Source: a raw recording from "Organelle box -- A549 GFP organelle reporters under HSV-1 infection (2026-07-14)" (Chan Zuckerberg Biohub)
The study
Live A549 human lung adenocarcinoma cells, each well carrying one GFP-tagged organelle marker, are left uninfected or infected with mCherry-tagged herpes simplex virus 1 (HSV-1) at MOI 3 and imaged every 3 h on a spinning-disk confocal.

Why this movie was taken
It is one field of many in a survey of organelle markers with and without infection, not chosen for what it shows. This is an infected field, well D4; other fields with this marker include uninfected controls (wells A4, B4). Top left: GFP-MAP1LC3B, an autophagosome marker, maximum projection that may not span the whole cell depth. Top right: label-free phase, one plane. Bottom left: viral mCherry, which reports infected cells, one plane. Bottom right: Hoechst (DNA), one plane. Six frames, at 0, 3, 6, 9, 12 and 15 h after virus was added; 0.351 µm per pixel. Fluorescence is shown at reduced size with gamma 0.7 and fixed contrast; the brightest parts can saturate. Bleaching, drift and focus are uncorrected. Cells can move, divide or detach unseen between frames.

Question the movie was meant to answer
Do the GFP-MAP1LC3B signal, cell shape, nuclear DNA stain and viral mCherry change over 15 h after virus addition, and if so when, where and in which cells?

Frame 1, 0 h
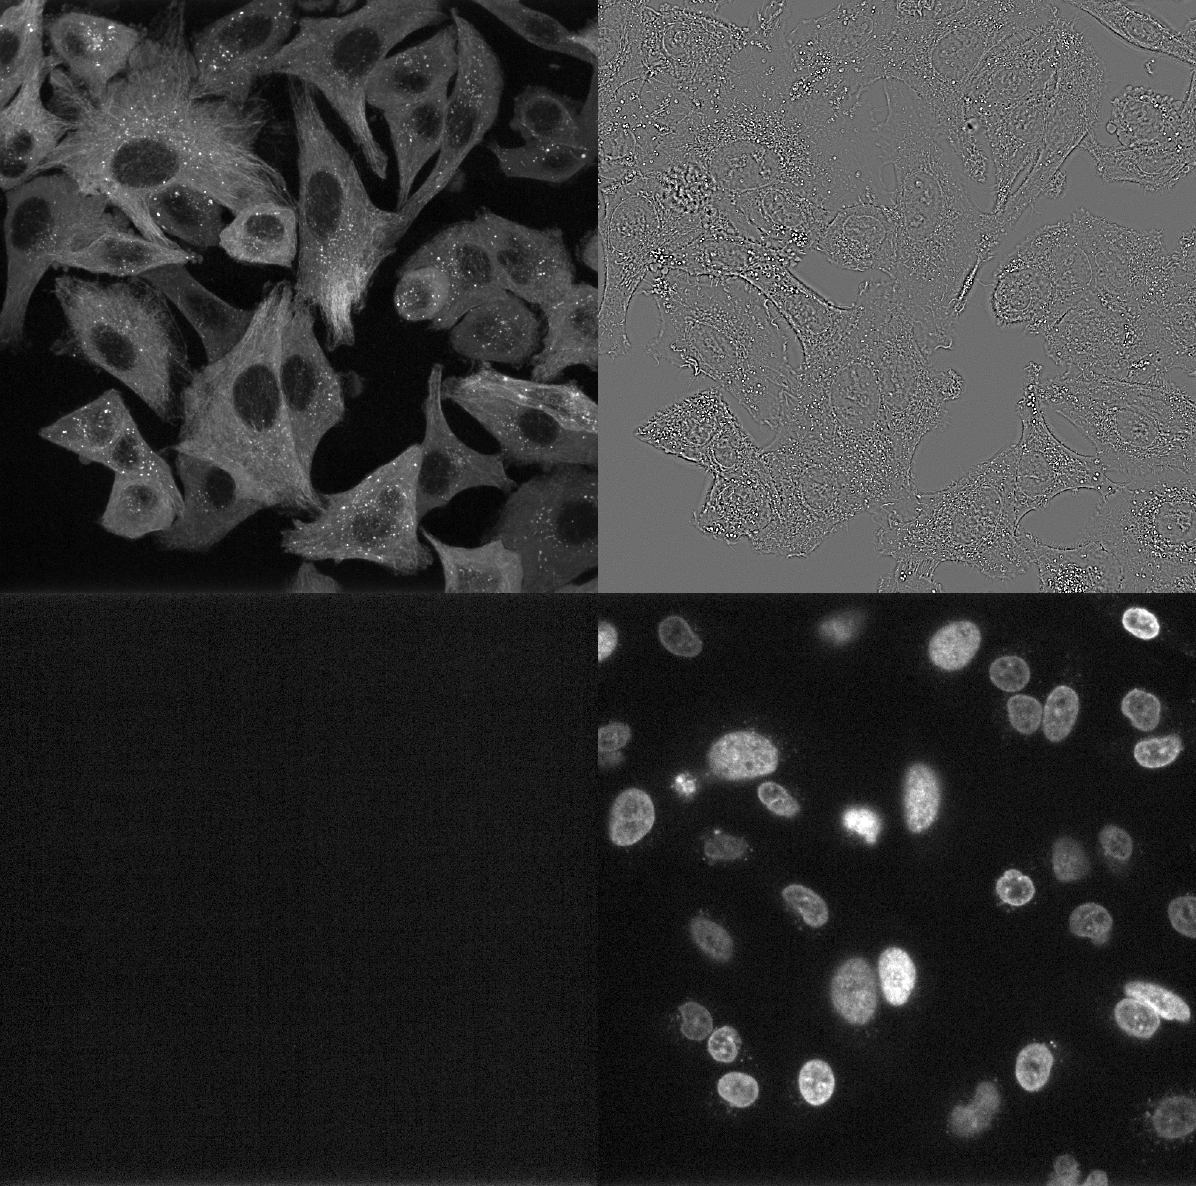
These A549 lung carcinoma cells are at an uninfected-looking baseline, with basal autophagy running and no detectable viral protein. GFP-LC3B reports two pools: soluble LC3B spread through the cytoplasm, and LC3B conjugated to lipid on autophagosome membranes, which concentrates into puncta. Most cells are spread and show a diffuse pool with a variable number of puncta, and their nuclei are relatively dark. In several large cells LC3B also follows fine filaments running to the edge, probably microtubules, which LC3 is known to bind. Puncta number alone cannot separate autophagosome formation from slow lysosomal clearance.

The experiment adds HSV-1, which in other work delivers its genome to the nucleus, expresses genes in sequence, builds replication compartments that push host chromatin aside, and counters autophagy partly through ICP34.5 binding Beclin 1. At MOI 3 most cells should receive virus, though not in synchrony. The mCherry panel holds only background noise, as expected before new viral protein accumulates.

Hoechst shows mostly smooth oval nuclei with textured chromatin and darker patches that are probably nucleoli. One compact, very bright, irregular nucleus and a small clumped body nearby could be dying or mitotic cells; being present at time zero, they are unlikely to result from infection.

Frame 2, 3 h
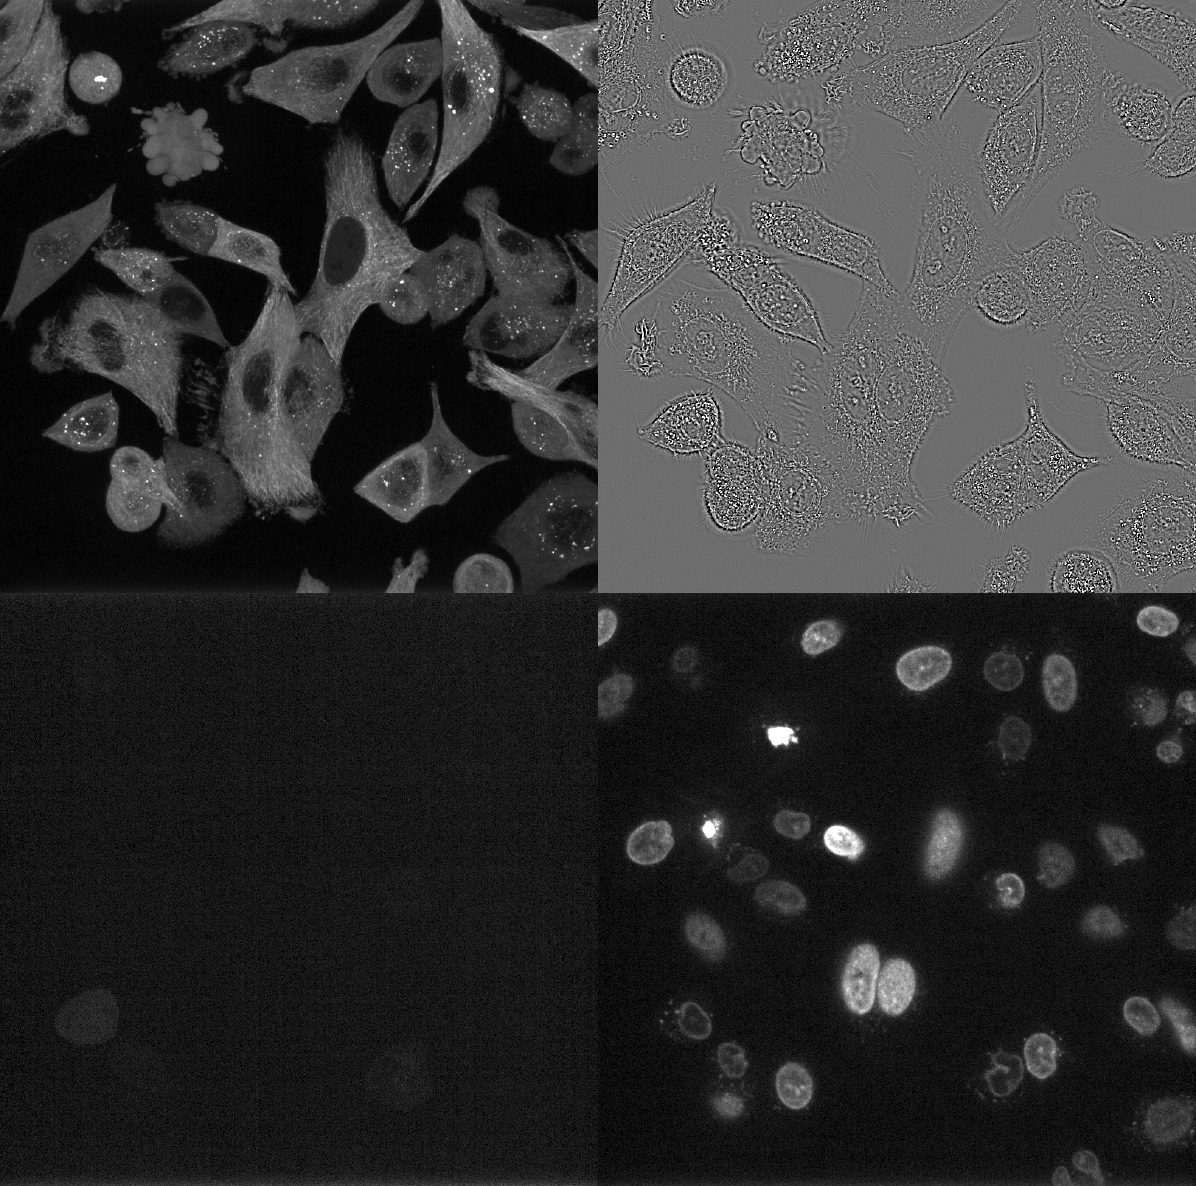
Infection has begun to show, unevenly, as viral mCherry becomes faintly detectable in a small triangular cell and, more weakly, in another small cell; two or three others are at the limit of detection. Both have contracted since 0 h, and their nuclei now show a dim interior inside a thin Hoechst rim. This fits viral replication compartments pushing host chromatin outward, though focus could exaggerate it. A few cells without clear mCherry show similar rims, perhaps because reporter lags nuclear change.

Across the field, many cells have narrowed or rounded, opening gaps and leaving retraction fibres, probably from weakened adhesion; cell cover falls from about 70% to 53% of the field. Uninfected cells spread further over the same interval, so the contraction probably belongs to infection. Where the largest spread cell lay, there is now a rounded, blebbing cell with one compact, unfragmented, intensely condensed DNA mass. This is most likely a cell in mitosis, since dividing cells in an uninfected well look the same, rather than apoptosis.

LC3B puncta look coarser in some contracted cells, which compaction alone could produce, while large spread cells keep LC3B filaments. The compact bright nucleus noted at 0 h now looks smoother in an intact cell, making death there less likely.

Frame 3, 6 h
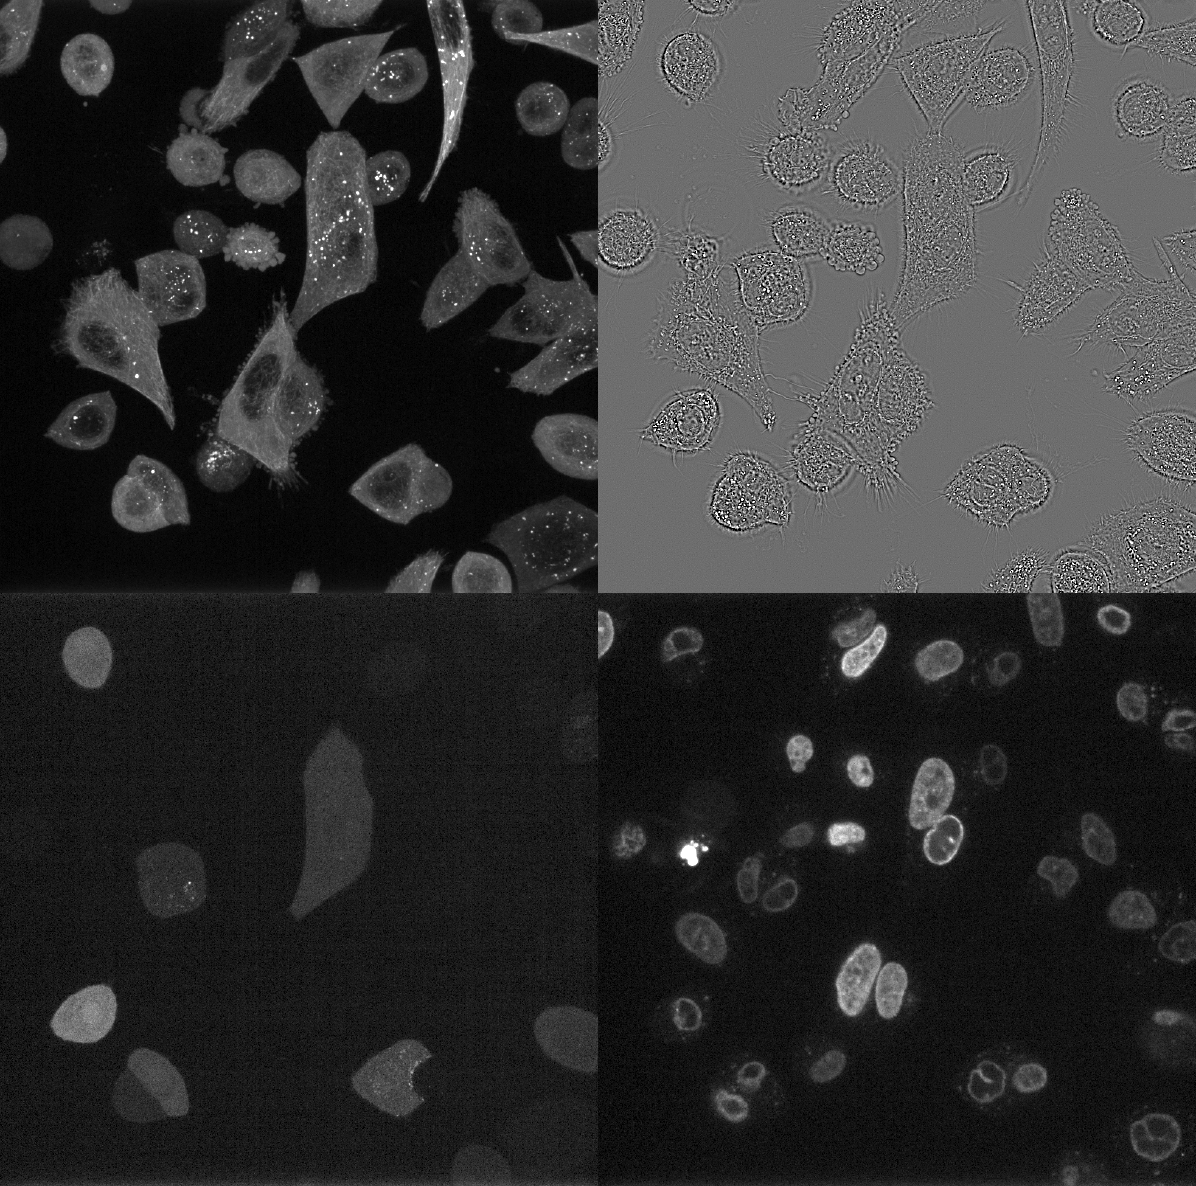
Viral gene expression is now spreading through the population, as expected for asynchronous infection: mCherry marks roughly ten cells clearly and several more barely. The small triangular cell that led is still among the strongest. In it and several other positive cells, Hoechst outlines a thin rim, sometimes crossed by a strand, around a dim interior, strengthening the replication-compartment reading. One mCherry-positive cell with two nuclei also has small mCherry foci, mostly inside one of them.

The cell with the condensed DNA mass at 3 h has most likely divided: two small rounded cells with compact, intact nuclei and no clear mCherry lie in its place.

LC3B does not respond uniformly. A large central cell that had fine LC3B filaments at 3 h, probably the same one, is now narrower and mCherry-positive, with dozens of bright puncta and few filaments. Autophagosomes may be forming there or clearing slowly. It now contains two nuclei, one already rimmed. A small rimmed neighbour that touched it at 3 h is no longer separate, so fusion is possible. The triangular cell instead shows fewer puncta, which would fit later viral suppression of autophagy, but one cell cannot establish that.

Contraction is broader than reporter expression: mCherry-negative central cells have also retracted, though they keep some filaments. The cell with the compact bright nucleus now blebs without detectable mCherry, but its nucleus is not fragmented, so blebbing alone does not show death.

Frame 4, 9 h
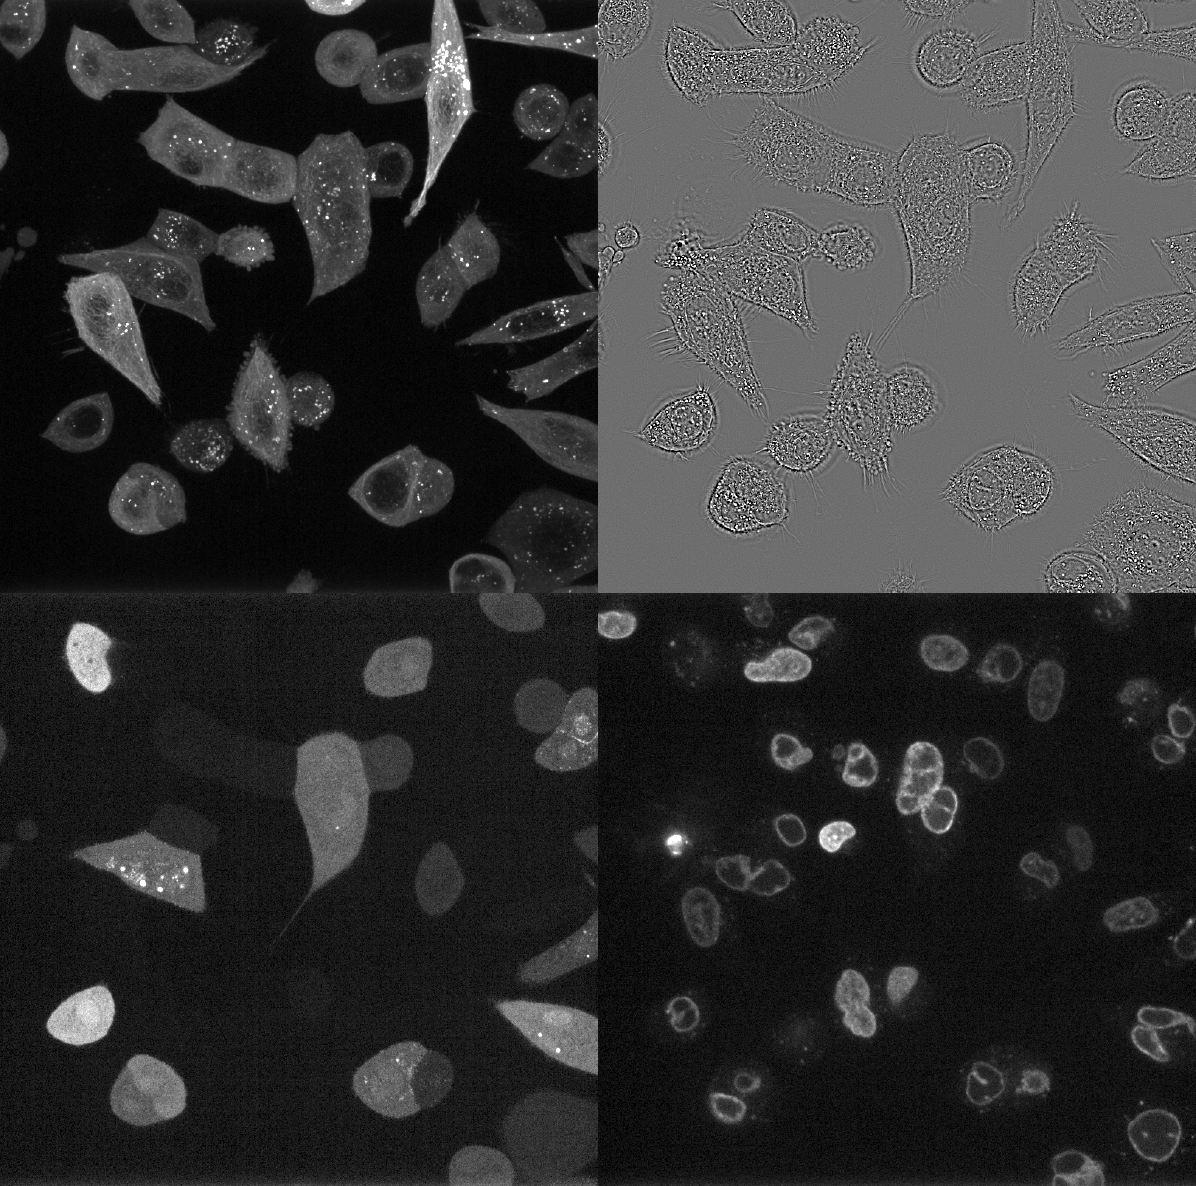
Viral expression has climbed steeply: mCherry now marks about twenty cells clearly and several more faintly, and the early triangular cell is far brighter, with its nucleus standing out above its cytoplasm. The binucleate cell, now spread, carries larger mCherry foci, most of them inside its two nuclei. They may be viral assembly or replication sites, or aggregates of the tagged protein, which isn't specified. Another pair of positive cells concentrates mCherry in a line along their shared border, perhaps viral protein or virions sent to the junction.

Chromatin follows. In the large central positive cell, a nucleus that was textured at 6 h is now partitioned by bright strands around dim spaces, beside one already rimmed, as expected if replication compartments enlarge and merge. The two probable daughters of the 3 h mitosis are only barely positive yet show similar clearing, so nuclear change can precede strong reporter signal and recent division did not spare them.

The brightest mCherry cells, including the triangular one, hold few LC3B puncta, while a reporter-negative spindle cell is packed with them. The positive central cell keeps many, however, and across the field puncta density does not yet follow mCherry, so suppression is not established.

Shape changes run both ways. The two daughters have respread, as cells normally do after mitosis, and the binucleate cell has respread too, whereas reporter-negative filament-bearing cells narrowed further. The blebbing cell persists without mCherry or visible nuclear fragmentation.

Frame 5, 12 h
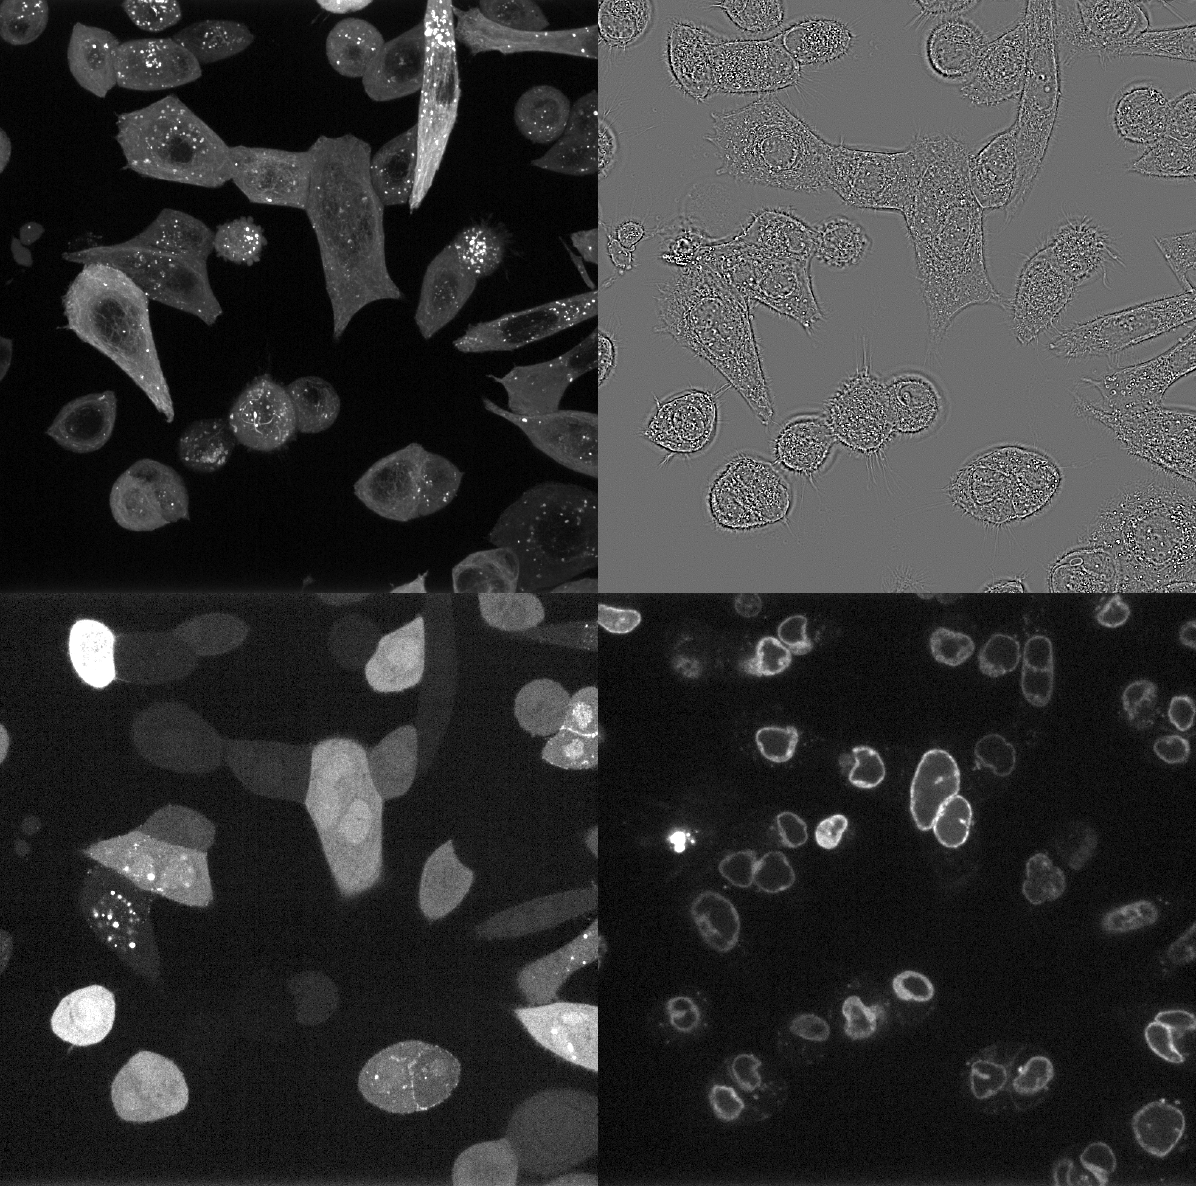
Infection is now maturing in cells that were lit earlier while still recruiting new ones, so that most cells carry some mCherry. In the large central cell, mCherry has risen and now stands out in both nuclei. The chromatin strands that divided its larger nucleus at 9 h have mostly gone, leaving a swollen dim interior inside a thin rim, as expected if replication compartments merged. In the long LC3B filament-bearing spindle cell, now faintly positive, a nucleus that was textured at 9 h has cleared into two dim spaces separated by one chromatin strand.

The central cell has lost most of its LC3B puncta. Nearby, a reporter-negative rounded cell is packed with puncta beside an mCherry-positive partner with few. Across the field, puncta are now sparser in cells with more mCherry, a link absent at 9 h. This fits viral suppression of autophagy, but LC3B cannot separate blocked formation from faster clearance, and rounding stacks puncta in the least infected cells.

A filament-bearing cell negative at 9 h now holds large mCherry foci over faint diffuse signal. The foci lie inside its Hoechst-outlined nucleus, so nuclear viral protein assemblies or aggregates of the tagged protein are more likely than uptake from the positive neighbour.

The small clumped DNA body present since 0 h remains, with little LC3B around it, and is probably the remnant of a cell that died before infection could act. A central reporter-negative cell has rounded.

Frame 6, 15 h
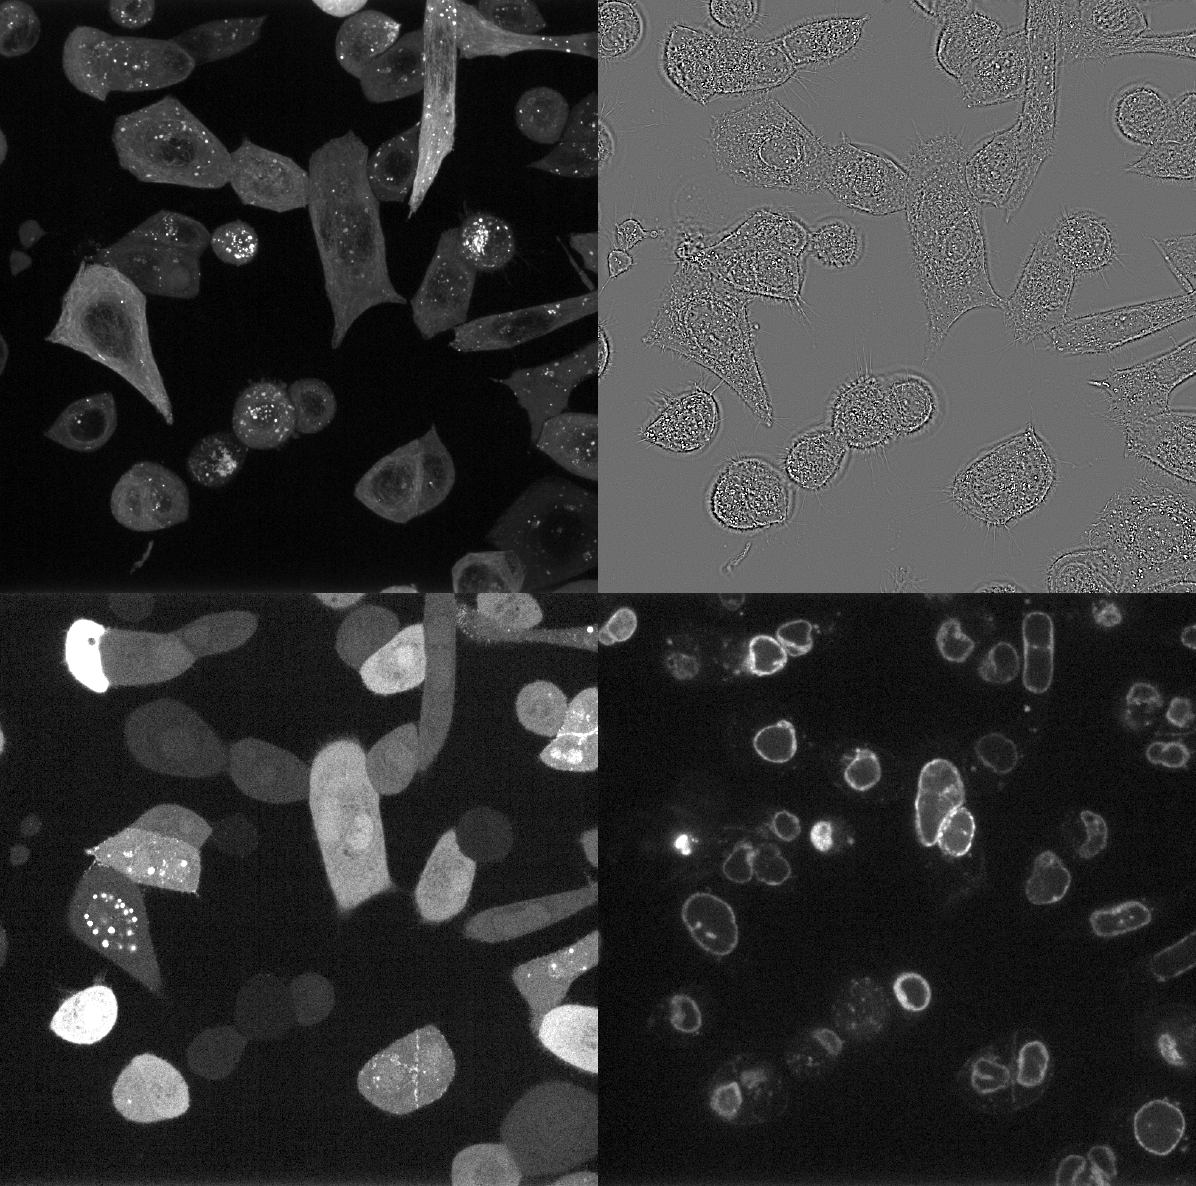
Infection has reached nearly every cell in view. Several rounded, puncta-rich cells that lacked mCherry at 12 h are now faintly positive, the long LC3B filament-bearing spindle cell has brightened from a faint start, and most earlier cells brighten further.

In the cell with nuclear mCherry foci, the foci are now rounder and larger and many sit in a ring just inside the Hoechst rim, while diffuse mCherry has risen. They may be capsid or replication sites, though tagged capsid protein can also aggregate in the nucleus without capsids [PMC3432071]. Other puncta-bearing cells keep mCherry along their shared borders, where it has become more continuous in one pair. This could be viral protein or virions, since HSV-1 progeny are known to be delivered to cell junctions for spread to neighbours [PMC8704881].

The LC3B pattern extends only partly: a cell beside the brightest mCherry cell has lost some of its large puncta as its mCherry rose, whereas faintly positive rounded cells stay packed. Across the field the link between more mCherry and fewer puncta is weaker than at 12 h, so this fits suppression as infection advances without proving it.

The spindle cell's nucleus has lengthened to about 31 µm, but the chromatin strand across it persists, so its two dim compartments have enlarged without visibly merging. The formerly blebbing cell is now smoother and faintly mCherry-positive, its DNA still compact and unfragmented, so its earlier negativity did not exclude infection.

